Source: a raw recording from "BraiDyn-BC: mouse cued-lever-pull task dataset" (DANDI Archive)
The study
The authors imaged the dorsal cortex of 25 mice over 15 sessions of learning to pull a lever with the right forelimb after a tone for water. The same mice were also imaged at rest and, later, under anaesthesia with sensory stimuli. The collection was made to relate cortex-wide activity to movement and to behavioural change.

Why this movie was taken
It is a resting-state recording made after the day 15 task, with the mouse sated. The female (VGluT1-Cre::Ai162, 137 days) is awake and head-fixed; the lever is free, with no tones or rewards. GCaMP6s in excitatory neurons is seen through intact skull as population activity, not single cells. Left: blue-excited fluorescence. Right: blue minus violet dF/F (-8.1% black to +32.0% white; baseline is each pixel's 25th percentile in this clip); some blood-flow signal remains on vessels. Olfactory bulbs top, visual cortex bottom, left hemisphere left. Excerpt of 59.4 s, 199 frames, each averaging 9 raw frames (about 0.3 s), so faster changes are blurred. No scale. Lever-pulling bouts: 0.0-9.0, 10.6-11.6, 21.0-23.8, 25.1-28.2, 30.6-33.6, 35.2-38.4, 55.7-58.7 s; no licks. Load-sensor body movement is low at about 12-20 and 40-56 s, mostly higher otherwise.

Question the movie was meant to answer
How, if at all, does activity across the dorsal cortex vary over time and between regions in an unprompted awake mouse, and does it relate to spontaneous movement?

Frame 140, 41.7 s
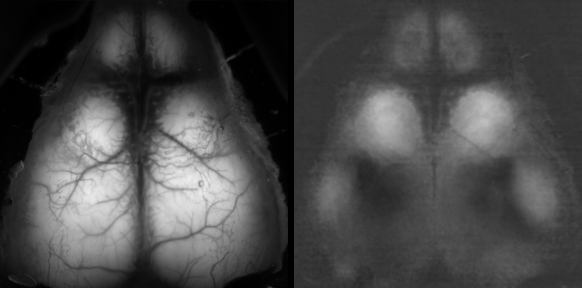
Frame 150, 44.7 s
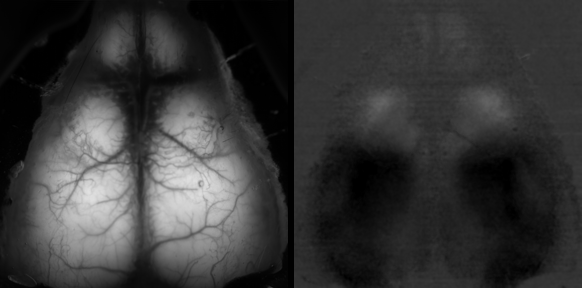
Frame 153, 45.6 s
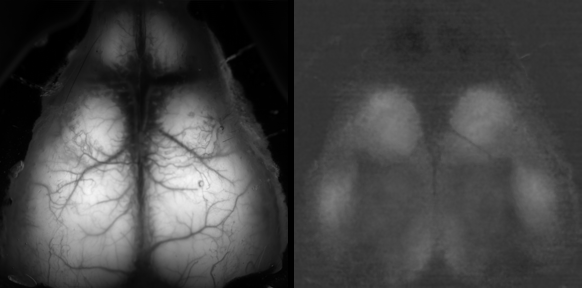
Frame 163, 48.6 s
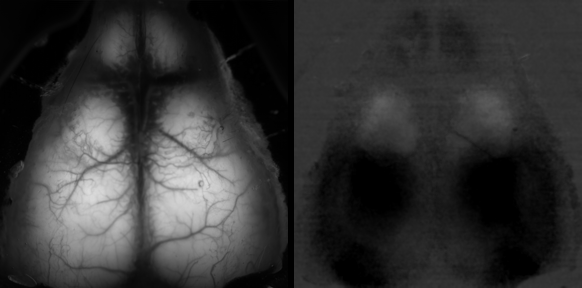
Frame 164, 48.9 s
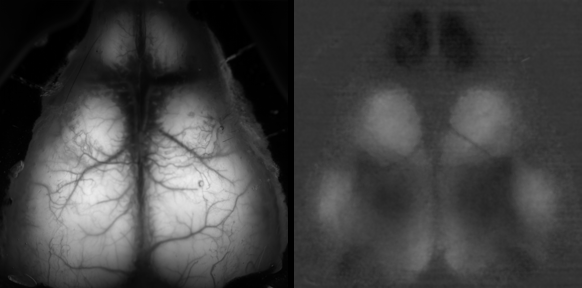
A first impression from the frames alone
Troughs differ by state: they spare the network that dominates each state. Seen: troughs around movement (9.9, 24.9, 39.0 s) are deepest in frontal and lateral cortex and leave posterior activity. Troughs in stillness (44.7, 48.6 s) are deepest in the medial parietal patches, the area most active in movement, and leave frontal cortex raised. At 48.6 s the parietal hole is almost a negative imprint of its movement-state patch. It goes below its own quiet level, so tonic firing may have been withdrawn. Inference: these may not be one global down-state but two network-specific silences, perhaps from different thalamic withdrawal or from inhibition between the networks. Local and global down-states are known; this state-dependent complementarity is what deserves testing. The per-pixel 25th-percentile baseline could exaggerate it.

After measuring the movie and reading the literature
Brain-wide dips ride on state-dependent activity levels
In one awake mouse, brief cortex-wide dips look different in movement and stillness largely because they start from different activity levels; the region that seemed spared during movement usually fell the most (9 of 12 dips).

The first reader saw that brief falls in cortical activity look different by state: around movement they leave parietal and visual cortex bright, while in stillness they carve a hole in parietal cortex and leave frontal cortex raised. They suggested two network-specific silences that spare whichever network dominates. The decisive tests (full-rate data from many mice, spikes) could not be run; the within-clip test of sparing came out against the idea.

The pictures are right at the level of brightness. At 48.6 s parietal cortex is at -8% in both hemispheres and frontal at +4%. That parietal value is the lowest of 77 quiet frames, in blue alone too, so it is neither mainly blood signal nor baseline. Parietal ends above frontal in 8 of 12 movement troughs and 0 of 17 still ones. But the clip holds few state blocks, and a circular-shift test of the opposite maps gives p = 0.18. The pattern recurs in another session of the same mouse and in none of three other mice.

The word 'spare' fails. A silence is judged by how far activity falls. Parietal, the dominant region in movement, falls more than frontal in 9 of 12 movement troughs, with three exceptions; for example 27.7 to 1.6% before 24.9 s while frontal goes from 1.8 to -4.8%. In stillness frontal falls in 15 of 17 troughs, by about as much as parietal (6.7 against 6.6 points on average). The slow map of neighbouring frames explains about three quarters of the spatial variance at troughs. So the complementary pictures mostly reflect the different levels on which broad dips sit (inference).

Against a wholly state-independent dip, the parietal share of the fall is somewhat larger in movement (p 0.066 overall, 0.041 in the 12 deepest). That is the reverse of sparing. In other mice the slow map explains little, so I claim this for one mouse only.

Other limits: posterior sparing depends on the blood-flow subtraction; at 24.9 s parietal minus frontal is +6.4 with it and -0.8 in blue, though hyperaemia dims blue light. The frames at 9.9 and 39.0 s are on the falling flank, and these troughs lie at pauses or ends of lever pulling. Averaging to 0.3 s may merge separate local events.

The source passages read do not analyse such troughs. State-dependent frontal versus posterior activity is known (PMC10592480), as are global and local wakeful states (PMC6331430). Cause, silence of neurons, thalamus and inhibition are untested. Low interest.

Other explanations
1. Two network-specific silences that spare the dominant network. About 7%. FOR: opposite level maps (8 of 12 versus 0 of 17). AGAINST: parietal falls more than frontal in 9 of 12 movement troughs; frontal falls in 15 of 17 still troughs.
2. Blood-flow subtraction inflates the contrast. About 85% that it affects the size, 10% that it is the whole story. FOR: parietal minus frontal at 24.9 s is +6.4 with subtraction, -0.8 in blue; at 9.9 s +3.2, -0.1; at 48.6 s -11.0, -4.8. AGAINST: violet falls in parietal cortex in movement, as hyperaemia would give, so blue alone probably underestimates activity (inference); the still parietal hole and the trough counts persist in blue.
3. Ends or pauses of movement. About 50% as a contributor. Troughs at 10.2, 24.9 and 39.6 s fall in gaps or after lever bouts, so they may be offsets, with slow GCaMP6s decay leaving posterior signal (inference). Parietal is still falling at 9.9 and 39.0 s.
4. Baseline: adds nearly a constant per pixel; cannot create falls or change rank among quiet frames. 5%.
5. Display or averaging: black clipping reaches 6.8% of the panel at frame 163, so the darkest values are underestimated; left parietal saturates in 8.6% of samples, affecting blue peaks. Averaging 9 raw frames (0.3 s) can blur sequential local dips into one broad dip; not testable here and could hide fast separate events. The 59.4 s excerpt has only a few state blocks, which alone could produce a level-state association (shift p 0.18).

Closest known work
Nearest: PMC10592480 (opened by keyword): wide-field neural imaging in spontaneously behaving mice; sensory activation in locomotion, large anterior-lateral frontal fluctuations at rest that shrink in locomotion, frontal desynchronised from posterior cortex in sustained rest. Same: frontal versus posterior activity depends on movement state. Differs: correlation and variance states, no trough maps. Left over as new: only the trough-by-trough description, which here follows mostly from levels.
PMC6331430 (opened by keyword; review): wakeful states have global and local components; local activation or deactivation in quiet wakefulness among linked areas. Differs: electrophysiology.
PMC4686423 (opened by keyword): thalamic reticular activation makes local OFF periods in awake mice. A mechanism lead only.
PMC9722264 (opened by keyword): persistent versus slow-wave activity with silent periods, mostly under anaesthesia.
PMC5444901, PMC7758730 (not opened; search results): inhibition in up/down transitions; global desynchronisation with engagement.

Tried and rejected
Pixelwise slope of drop on preceding state: main median -0.24, no different from non-trough times (-0.31), so regression to the mean; not used. Per-region regression of blue on violet gave negative slopes (parietal -1.53), because activity and hyperaemia are coupled; under it the movement-trough sparing disappears (24.9 s: -12.5) and the still contrast shrinks (48.6 s: -2.2); I regard it as invalid here but report it. Label-shuffle p values for levels are optimistic; circular shifts give 0.18. The first additive fit (87%) used a smooth map that included the trough; replaced by 75%. Trough counts repeated at three prominence thresholds, two references and in blue.

